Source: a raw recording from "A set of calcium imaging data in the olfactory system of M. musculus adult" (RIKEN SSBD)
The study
In vivo two-photon GCaMP imaging of the adult mouse olfactory system (sensory neurons, their axon terminals in glomeruli, mitral/tufted cells), comparing activity during nasal airflow and during odors at several dilutions.

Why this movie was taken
It is one trial of a concentration series that also has 'Hex' odor and blank trials. The mouse is alive and tracheotomized, with artificial sniffing, one cycle per 0.6 s (inferred). GCaMP3 (brighter when calcium rises) is in mitral/tufted cells, inferred to be dendrites in glomeruli. Odor: butyric acid 1:2700 (inferred from the file label). Stimulus times are not recorded; onset at about 55 s is inferred from other trials of the series and may not hold here. Both panels show the same 509 x 24 µm strip, 0.66 µm per pixel, enlarged 3x. Top: fluorescence, fixed contrast, lightly smoothed. Bottom: dF/F against the mean of 48-53 s, 4 µm blur, detector offset not subtracted: black no change, red +30%, yellow +80%, white +150% or more, blue -25%, cyan -50%. 207 frames, 0.106 s apart, each the mean of 3 scans, cover 48.0-69.8 s of a 73 s recording. No motion or bleaching correction, so shifts of the tissue can also change the colors.

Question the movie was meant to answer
Does mitral/tufted cell calcium change around presentation of this odor dilution, and if so where, when and in which direction?

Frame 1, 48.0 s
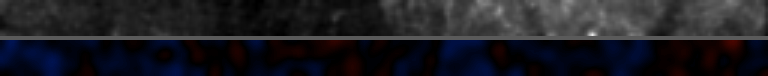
Mitral and tufted cells are the output neurons of the olfactory bulb, and this strip probably crosses the dendritic tufts they extend into several neighbouring glomeruli. Each glomerulus gathers sensory axons carrying one type of odorant receptor. Those axons release glutamate onto the tufts, and the resulting depolarization and spiking let in the calcium that GCaMP3 reports. Periglomerular, short-axon and granule cells provide inhibition, so an odor can excite one glomerulus's output neurons while suppressing another's. In other work, airflow alone also drives sensory neurons, partly through their mechanical sensitivity, so artificial sniffing every 0.6 s may keep this circuit active even without odor. Dilute butyric acid will test which tufts gain or lose calcium against that background.

For now the tufts appear to be at rest. Resting fluorescence is uneven, with a brighter, finely textured stretch of neuropil beside a dimmer one and a few compact bright spots, perhaps dendrites cut in cross-section; this reflects indicator content and tissue structure as much as activity. Calcium departs only weakly from baseline, in small scattered rises and dips that fill no glomerulus-sized domain. This moment lies inside the reference window, so such patches could be sniff-linked fluctuation, noise or slight tissue movement.

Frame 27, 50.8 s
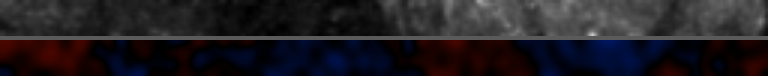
The mitral/tufted tufts are still in their pre-odor state, but they are not silent: their calcium rises and falls by about 3-6% around rest with a period of 0.6 s, so each artificial sniff is probably already driving them. The swings span glomerulus-sized stretches. At 49.4 s much of the brighter neuropil is slightly up and at 49.8 s most of the strip is down; now one part of the bright neuropil is slightly up while its neighbour beside the dark gap is down, because that neighbour runs a little ahead in the cycle.

The tuft beyond the gap cycles at the same period about half a cycle out of step, peaking as the adjoining unit dips. The gap is therefore probably a border between glomeruli that receive different receptor inputs. In other work, sniffing-induced mechanosensation makes bulb output neurons oscillate in a glomerulus-specific manner [PMC12506969], which fits this arrangement. Rhythmic tissue movement is a weaker explanation, since the phase flips abruptly at the gap and the tissue itself barely moves. This sniff rhythm sets the flicker that an odor response must exceed.

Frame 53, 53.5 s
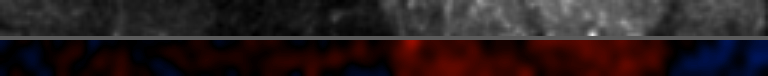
The mitral/tufted tufts are still following the sniff cycle around rest, and none has begun a lasting response. The tuft beside the dark gap gains about 9% at 51.2 s, most of the strip dips by 52.1 s, and the bright neuropil is up about 8% again by 53.5 s. These swings stay well below +30% and fall into the same 0.6 s rhythm, so the latest rise is another sniff peak rather than an odor response.

The order within each cycle is more informative. The bright neuropil contains two units: the one beside the gap rises first, at 52.9 s, and the part farther from the gap peaks about 0.1 s later, at 53.1 s, when its neighbour is already falling. The rise stops sharply at the gap, and the tuft beyond again goes the opposite way, peaking near 53.2 s. Three neighbouring stretches with three different phases are probably three glomeruli, whose receptor neurons respond to airflow with different delays. Local inhibition may help set those delays.

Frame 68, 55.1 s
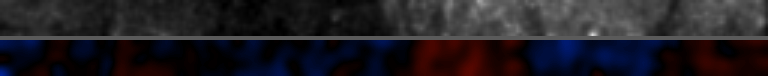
The mitral/tufted tufts still show no sustained odor response as the inferred onset arrives. The clearest separate event is confined to one thin, curved process in the dim neuropil: it brightens by 53.7 s, stays about 10-15% up through 54.3 s and is back at rest by 54.8 s. The surrounding neuropil is in its sniff trough at 54.0 s, so a field-wide brightening does not explain it. A brief burst in a single mitral or tufted dendrite could open calcium channels and give such a transient, with GCaMP3 lengthening the decay, but the process drifting briefly into focus could look the same.

The part of the bright neuropil farther from the gap peaks at 12-14% at 53.6, 54.2 and 54.9 s, one sniff apart and somewhat higher than before; by 55.1 s it remains slightly up while its neighbour is at its low, which again separates the two units. The tuft beyond the gap peaks about 0.2 s after them each time, at 53.8, 54.5 and 55.0 s. That regular lag makes its opposition a fixed phase difference in the response to airflow, which supports a glomerular border.

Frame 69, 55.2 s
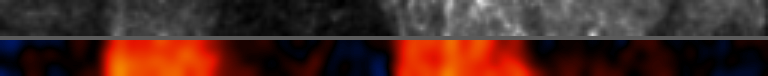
Two groups of mitral/tufted tufts have abruptly switched on, in what is probably the first response to butyric acid. Between 55.1 and 55.2 s calcium signal jumps to about 40% and 35% above rest in two separate, glomerulus-sized domains: one in the dim neuropil, about 73 µm wide, and one about 83 µm wide in the part of the bright neuropil farther from the gap. Raw fluorescence rises in both, while the tissue between them and the adjoining bright unit stay near baseline. Tissue movement would hardly produce such selective, sharp-edged changes.

The adjoining unit's silence strongly supports two glomeruli in the bright neuropil. The two active ones probably receive axons whose receptors bind this odor, and one sniff could deliver it to both sensory populations together. In other work, slow excitatory events are synchronized among the excitatory cells of one glomerulus but not between glomeruli [PMC6709216], which could explain why each domain rises as a block. A shared sniff-driven or spontaneous burst remains possible until the signal proves sustained.

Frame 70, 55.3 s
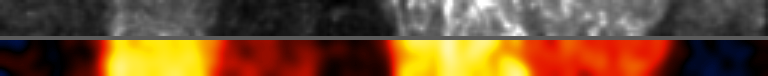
The odor-like response is both growing and recruiting a third glomerulus. In the first two domains, mitral/tufted calcium climbs to roughly 80-100% above baseline, while the bright unit beside the gap, near rest one frame ago, jumps about 30-50% across its width. Its rise stops at the gap and the tuft beyond stays at or slightly below baseline, which strengthens the case for a glomerular border there.

The adjoining unit's silence was therefore a delay of about 0.1 s rather than a lack of response, though distinct timing still supports two glomeruli. Its first jump nearly matches the early domains' first jump, so it seems to start later rather than merely climb more slowly. Weaker-binding receptors, or early periglomerular inhibition, could hold its output neurons below threshold longer.

The dim neuropil between the domains rises only weakly, perhaps from modest input or out-of-focus light from its active neighbour.

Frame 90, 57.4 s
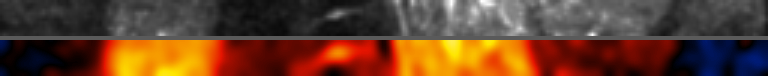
The odor response is now sustained, and every sniff is stamped on it. In the two early domains mitral/tufted calcium peaks at 55.4-55.5, 55.9, 56.6 and 57.1 s, about 0.6 s apart, and falls back between. The bright one reaches about 130% above baseline on average at 56.0 s, with patches passing 150%, and its counterpart about 122%. Both then step down, to peaks near 105% at 57.1 s and a trough near 60% at 57.4 s. This far outlasts any earlier sniff swing. Each sniff probably renews glutamate release from receptor axons, while receptor adaptation or presynaptic inhibition lowers the level from sniff to sniff.

The later-starting unit peaks near 50% on the first two sniffs, then 38% and 27%, with troughs falling to 13%, as expected of weaker drive.

The thin curved process activates after the domains and remains elevated with little sniff rhythm, suggesting a dendrite recruited by the odor. The dim neuropil peaks near 40% at 55.6 s and fades while its neighbour stays high, which weakens an out-of-focus explanation. The tissue slips by about 1 µm around 56-57 s, so focus may add to these slow changes. The tuft beyond the gap loses its rhythm and sinks to about -6% by 57.4 s, an early sign of suppression.

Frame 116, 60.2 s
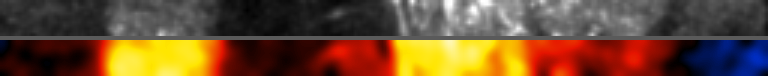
The mitral/tufted response is still being driven, and each artificial sniff now produces one calcium wave. The early glomeruli peak at 57.7, 58.4, 58.9, 59.5 and 60.1 s, every 0.6 s, at about 95-83% above baseline in the dim neuropil and 90-79% in the bright one, with troughs of 50-58% and 44-50% between. Their sniff modulation is about 18-20%, four times its pre-odor size, and the step-down from wave to wave has nearly stopped by 59.5 s. The later-starting unit swings with them between about 6-10% and 20-24%.

The odor also reorders the cycle. Compared with pre-odor sniffs, the early pair peak about 0.07-0.09 s sooner and the later-starting unit about 0.04 s later, so the unit that used to lead now trails. Stronger receptor drive probably advances firing; weak drive or inhibition may delay it.

The thin process fades to about a third of its height, so its dendrite may be adapting or inhibited, or leaving focus. The tuft beyond the gap stays about 7-10% down and loses its sniff rhythm almost completely. It does the same with 'Hex' odor but not in a no-odor trial, so this is odor-evoked suppression rather than bleaching or drift. Lateral inhibition could cause it, but in other work suppressed tufts nearly always receive less glutamate [PMC8059884], so reduced sensory drive is equally likely.

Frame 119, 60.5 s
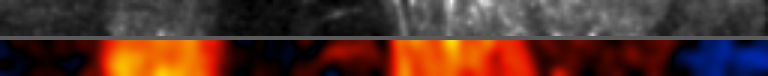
The early glomeruli's output neurons are falling from one sniff-linked peak toward a trough, while butyric acid probably still drives them. Mitral/tufted calcium drops from about 84% to 53% above baseline in the dim neuropil and from 83% to 43% in the bright one within 0.3 s, mostly by 60.4 s and then more slowly. Half a 0.6 s cycle fits receptor input lapsing between sniffs, while calcium is pumped out of the dendrites and periglomerular inhibition probably curbs further release and firing.

The later-starting unit falls in parallel, from about 23% to 8%, so weak drive barely carries it through the trough. In the early bright glomerulus, one elongated process falls from about 115% to 63% while tufts at the border fall from 70% to 33%. Both lose roughly half in step, so the process differs in how strongly it is driven more than in how fast it clears calcium.

The tuft beyond the gap remains 8-10% down without rebounding or following the cycle, as expected if sniff-driven excitation there is being withheld.

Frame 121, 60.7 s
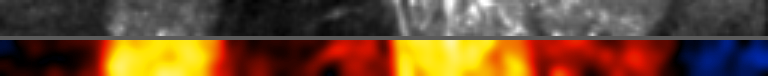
The next sniff has probably re-excited the odor-responsive glomeruli, as the trough predicted. Mitral/tufted calcium climbs from about 53% to 83% above baseline in the dim-neuropil glomerulus and from 43% to 79% in the bright one within 0.2 s, returning near its 60.2 s level roughly one 0.6 s cycle later. Renewed odor delivery would trigger glutamate release from receptor axons, and external tufted cells and dendritic coupling probably help each glomerulus rise together.

The rise is not quite simultaneous. The glomerulus in the dim neuropil gains two-thirds of its calcium by 60.6 s, the bright one only half, and the later-starting unit, climbing from about 8% to 22%, less than half. Within the bright glomerulus the elongated process and the border tufts rise in step, the process simply higher, so the delay belongs to the glomerulus rather than to single dendrites. Slower receptor activation or weaker drive could set it.

The tuft beyond the gap remains about 8-10% down and stays nearly flat through this cycle, as expected of tufts whose sniff-driven input is suppressed for as long as the odor lasts.

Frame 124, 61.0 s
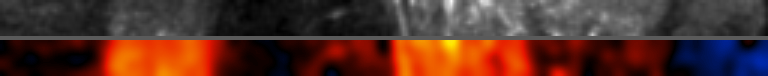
The odor-responsive glomeruli are entering the trough after the latest peak, completing another cycle that fits sniff-driven input. Mitral/tufted calcium in both early domains holds near 76-77% above baseline through 60.8 s, then falls to about 44% by 61.0 s. This low comes 0.5-0.6 s after the 60.5 s trough. The bright glomerulus returns to its previous trough level, but its counterpart in the dim neuropil goes lower than at any time since the response began, by nearly 10 percentage points from its last trough. Receptor axons probably release less glutamate between sniffs, while calcium extrusion and presynaptic inhibition from periglomerular cells could hasten the decline; the deeper low may be the first sign that drive is weakening.

In the bright early glomerulus, the elongated process again stays highest, falling from about 107% to 67% while the border tufts go from 63% to 37%, so it probably belongs to a more strongly driven dendrite.

The later-starting unit levels off near 22% and falls with the others to about 10%. The tuft beyond the gap stays about 8% down without following the cycle.

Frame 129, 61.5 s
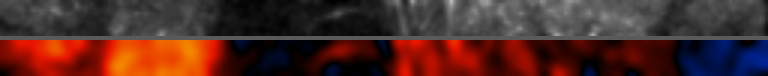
The odor-responsive glomeruli have stopped cycling together, and a previously quiet neighbour is switching on. In the early glomerulus of the dim neuropil, mitral/tufted calcium rebounds from about 43% at 61.1 s to 73% by 61.3 s, then falls to 46% by 61.5 s, one sniff after the last peak. The bright early glomerulus barely answers that sniff, holding near 36% and then sinking to about 18%. The later-starting unit still makes a small peak, 16% at 61.3 s, so the sniff itself was not missing. Odor may be ending, with a more sensitive receptor sustaining only the first glomerulus; selective adaptation or inhibition could also explain the split.

Beyond that first glomerulus, tufts at the strip's far end climb from baseline at 61.1 s to about 23% by 61.5 s, with one patch near 40%, and raw fluorescence rises too. The rise continues as its neighbour falls, so it is not spillover. The same tufts rise at this time in trials with 'Hex' odor and only weakly in a no-odor trial, so this is probably a response to odor offset. In other work, tufts activated after an odor differ from those active during it, perhaps through release from inhibition [PMC13066794].

The tuft beyond the gap remains down.

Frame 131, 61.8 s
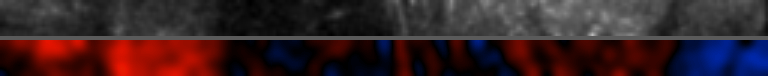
The butyric acid response is probably ending, and the two early glomeruli are shutting down at different rates. In the bright one, mitral/tufted calcium slides from about 18% above baseline to near zero, with small dips between processes that retain about 10%. The glomerulus in the dim neuropil falls steadily from about 46% to 22%. Both are now far below their earlier troughs, which never went under about 43% before 61.1 s, so a pause between sniffs is no longer enough to explain the decline. Receptor axons have probably lost most of their odor drive, leaving calcium to be cleared; slower odor unbinding, a more sensitive receptor or weaker inhibition could prolong activity in the second glomerulus. Strong adaptation or inhibition cannot yet be excluded.

The far-end tufts ease from about 23% to 13%, except for one patch near 25%, in step with the sniff trough that also lowers the later-starting unit to about 3-6%. That unit now stands above its formerly stronger neighbour, perhaps because inhibition lingers there. The tuft beyond the gap remains about 10% down, showing no rebound so far as excitation fades.

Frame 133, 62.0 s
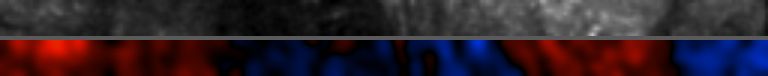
The glomerulus in the dim neuropil has now nearly shut down too: its mitral/tufted calcium falls from about 22% to 8% above baseline in 0.2 s. A rebound was due about now, one sniff after the 61.3 s peak, and none has appeared. The later-starting unit does rise on schedule, from about 6% to 12%, so airflow still arrives each sniff and what is missing is the odor's drive to the early pair. Calcium in the dim glomerulus has roughly halved every 0.2 s since 61.4 s, as if it were simply being cleared without new input. Strong adaptation or inhibition could also silence the pair, but odor offset explains both their loss and the far-end rise.

The bright early glomerulus slips to about 4% below baseline on average, up to 13% in places, with only traces left in its processes. Post-odor inhibition or loss of its resting sniff drive could do this, though the tissue has shifted slightly since before the odor.

The far-end tufts hold near 12-15%, with their patch near 28%, while their neighbour empties, suggesting dendrites with a separate drive. The tuft beyond the gap remains about 11% down.

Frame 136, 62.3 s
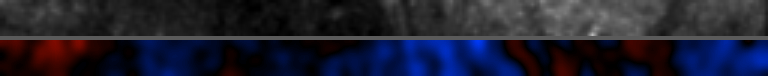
Both early glomeruli have now gone from odor excitation to below their pre-odor calcium level. In the dim neuropil, mitral/tufted calcium slips from about 8% above baseline to roughly 4% below it by 62.3 s. In the bright early glomerulus the dip spreads and deepens to about 10% on average and 18% in its deepest bands, erasing most of the last active traces. The rebound due near 62.0 s is now clearly missed. The undershoot fits prolonged periglomerular and granule-cell inhibition, or intrinsic after-hyperpolarization, cutting into the resting activity that airflow drives.

The later-starting unit also falls, from about 12% to near baseline, and the far-end patch, after a brief high near 33% at 62.1 s, drops to about 13% by 62.3 s. Both lows arrive where a sniff trough is due and together with each other, so they are probably the pause between sniffs rather than a shutdown. The tuft beyond the gap stays about 10% down.

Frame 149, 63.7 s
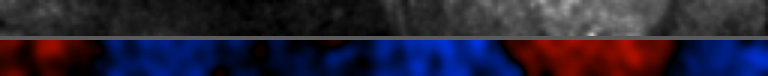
The odor-driven glomeruli remain below their pre-odor calcium level and have lost much of the sniff rhythm they had before the odor. The early glomerulus in the dim neuropil sinks from about 4% to 12% below baseline by 63.6 s; its bright counterpart stays about 10-12% down, and near 20% in its deepest bands. Before the odor each sniff moved both by 4-6%; now it moves the dim one by about 2% and the bright one by about 1%. Neither loses its rhythm in a no-odor trial. This persistence fits prolonged granule and periglomerular inhibition, after-hyperpolarization or weakened sensory drive better than a single airflow trough; a tissue shift may shape the fixed bands but would not stop the rhythm in these two alone.

The later-starting unit keeps cycling with the sniffs, peaking near 11% at 62.5-62.6 s, about 6% at 63.1 s and jumping to about 14% at 63.7 s. Airflow therefore still reaches the receptor neurons, and the quiet in the early pair is their own.

The far-end tufts cycle too, with peaks of 11-12% at 62.7 and 63.2 s above a raised floor, so their late activation has lasted. The tuft beyond the gap stays 8-11% down, still with little rhythm.

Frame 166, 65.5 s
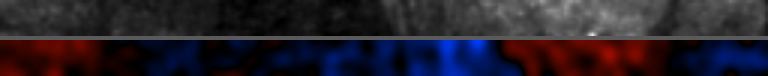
The two early glomeruli are recovering at different rates. In the dim neuropil, mitral/tufted calcium climbs in sniff-sized steps from about 9% below its pre-odor level to within 1-2% of it by 65.5 s, as if after-hyperpolarization or granule and periglomerular inhibition is wearing off. The bright one stays about 7-12% down and barely follows the sniffs. Its loss is deepest, near 20%, in fixed narrow bands, which a slight lasting tissue shift could sharpen, but its missing rhythm points to reduced drive or lasting inhibition.

The later-starting unit peaks with each sniff, at about 16-19% at 63.8 and 64.3 s, then 15% and 10%, with lows of 3-6% between. The raised envelope may be a weak post-odor excitation carried by ordinary airflow drive. The far-end tufts cycle the same way as a glomerulus-sized block, peaking near 16% at 64.5 s, about 0.2 s after that unit, and never falling below about 3%.

The tuft beyond the gap begins to recover: it rises from about 10% down to 4-6% down at 64.0 s and touches baseline at 65.1 s, with its sniff rhythm returning out of step with its neighbour. A suppressed tuft regaining its airflow drive explains both better than bleaching or focus drift.

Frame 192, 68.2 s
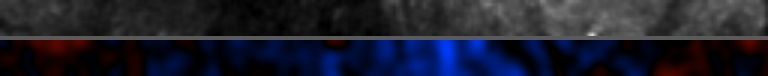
The early bright glomerulus remains in its post-odor low, while its counterpart in the dim neuropil has mostly recovered. Mitral/tufted calcium in the bright one stays about 5-12% below its pre-odor level, nearly 6 s after the response ended, and still swings by only about 2% with each sniff, less than half its pre-odor rhythm. Its deepest loss, near 20%, keeps to the same narrow bands, so a small lasting tissue shift may contribute, but lasting inhibition or reduced drive is needed to explain the weak rhythm. The dim glomerulus now wavers around baseline, reaching about 9% on the sniff peak at 67.5 s, which fits fading inhibition.

The later-starting unit goes on cycling at 0.6 s, with peaks of about 6-9% at 66.2, 66.7, 67.3 and 67.9 s and lows at or just below baseline between, the last at 68.2 s. The tuft beyond the gap does the opposite on every cycle, reaching about 2% above baseline at 65.8, 66.4, 66.9, 67.6 and 68.2 s. This alternation was there before the odor, so both its level and its sniff rhythm are nearly restored, as expected if odor suppression of that tuft has worn off.

The far-end tufts also cycle, between about 0 and 10%, with their raised floor mostly gone.

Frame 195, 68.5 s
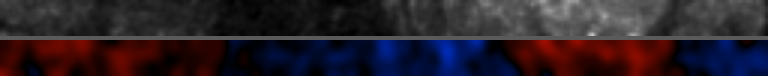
The later-starting unit is swinging back up on the next sniff, another airflow-driven cycle rather than a renewed odor response. Its mitral/tufted calcium goes from about 3% below baseline at 68.2 s to 11% above by 68.5 s, filling its territory from the bright early glomerulus to the gap. The recovered dim glomerulus and far-end tufts follow about 0.1 s later, each reaching about 6-7% by 68.5 s. A shared sniff could excite these separate receptor inputs with slightly different delays, and this unit led the others in the same way before the odor, so the pre-odor order has returned.

The early bright glomerulus now joins them weakly: it rises from about 11% to 5% below baseline on average, and its deepest bands ease from about 21% to 14% down. Lasting inhibition may be loosening, though the tissue also begins to slip back toward its pre-odor position about now, which could add to the gain.

The tuft beyond the gap falls from about 2% above baseline to 6% below as its neighbour rises, the half-cycle offset it has shown since before the odor.

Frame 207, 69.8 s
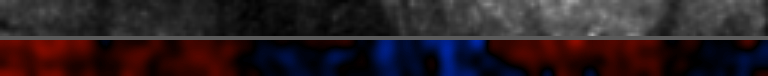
The odor response has not returned, and the surviving small swings are tied to artificial sniffing. The later-starting unit peaks near 11% above its pre-odor level at 68.5 s, then at about 8-9% at 69.1 and 69.7 s, keeping the 0.6 s cycle. The dim glomerulus and far-end tufts peak about 0.1 s later each time, at 6-12%, with lows at 69.0 and 69.6 s. Airflow probably drives these glomeruli weakly with different delays.

The tuft beyond the gap rises to about 5-6% at 68.7 and 69.4 s, as its neighbour sags. Its level and rhythm are now close to their pre-odor state, so its suppression was temporary. Because this alternation was present before the odor, glomerulus-specific timing of airflow drive explains it more simply than odor-evoked lateral inhibition.

The early bright glomerulus is slowly recovering: it lies between about 4% and 9% down and reaches 3% below its pre-odor level at 69.8 s, over 7 s after excitation ended, with the same bands still lowest, near 12%. Returning sniff drive fits this, but the tissue is also settling partly back. Strong excitation in the two early glomeruli remains the clearest odor effect, followed by suppression of the tuft beyond the gap; the early pair's afterglow of weak sniff rhythm suggests their post-odor loss was partly real.

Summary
Receptor axons excite mitral/tufted dendrites within glomeruli, while local interneurons restrain them; GCaMP3 reports the resulting calcium. From 48.0 to 55.1 s tufts rose and fell by 3-6% with each 0.6 s sniff, the tuft beyond the dark gap about half a cycle out of step. At 55.2 s two glomerulus-sized domains, one in the dim neuropil and one in the bright, switched on together. A third, between the bright domain and the gap, followed at 55.3 s. The early pair peaked at about 122% and 132% near 56.0 s and the third near 54%. Each sniff then gave one wave, stepping down to peaks near 80-85% by 59.5 s, while the tuft beyond the gap sank about 8-10% and lost its rhythm. The bright domain missed the 61.3 s wave that its counterpart made, and both were near or below baseline by 62.0-62.3 s. Both undershot by about 10% with weakened sniff rhythm: the dim one recovered by about 65.5 s, the bright one only partly by 69.8 s. Far-end tufts rose late, from 61.2 s.

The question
Yes, with attribution to butyric acid still probable because the stimulus was not recorded. Mitral/tufted calcium rises in two glomerulus-sized domains (about 73 and 87 µm wide) from 55.2 s until about 62 s, and more weakly in a third from 55.3 s (compare 48.0, 55.3 and 61.0 s). Onset matches the inferred odor time, and a no-odor trial of the same strip shows only the sniff rhythm. Calcium decreases in the tuft beyond the gap from about 57 s to 64 s: its level and rhythm fall together, as with 'Hex' odor but not in the no-odor trial, so this is odor-evoked suppression. Its cause, inhibition or reduced sensory drive, is not shown. The early pair's undershoot is probably partly real, since their sniff rhythm also weakens, but a tissue slip of about 1 µm around 56-57 s makes its size uncertain.

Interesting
1. The far-end tufts rise as the odor response fails, reaching about 23% at 61.5 s and staying slightly raised for several seconds. They do so at the same time with the stronger 'Hex' doses and only weakly without odor, so an offset response is likely, perhaps release from inhibition [PMC13066794]. Confidence is moderate; vary odor duration and image receptor axons alongside the tufts.

2. The odor reverses timing. Before it, the third glomerulus leads the bright early one within each sniff by about 0.08 s; during it, the early pair peak 0.07-0.09 s sooner and the third 0.04 s later, having also started one frame late. Stronger drive may advance firing and weak drive or inhibition delay it. The shift is consistent over seven cycles of one trial; test it with faster imaging across dilutions.

3. The bright early glomerulus responds most strongly, shuts down first and recovers last. Strong activity may recruit more inhibition or after-hyperpolarization. The staggered shutdown is clear; the depth of the lasting loss is not, because its fixed narrow bands may partly mark tissue displacement. Repeat with motion correction and a calcium-insensitive reference dye, then block GABA receptors locally.

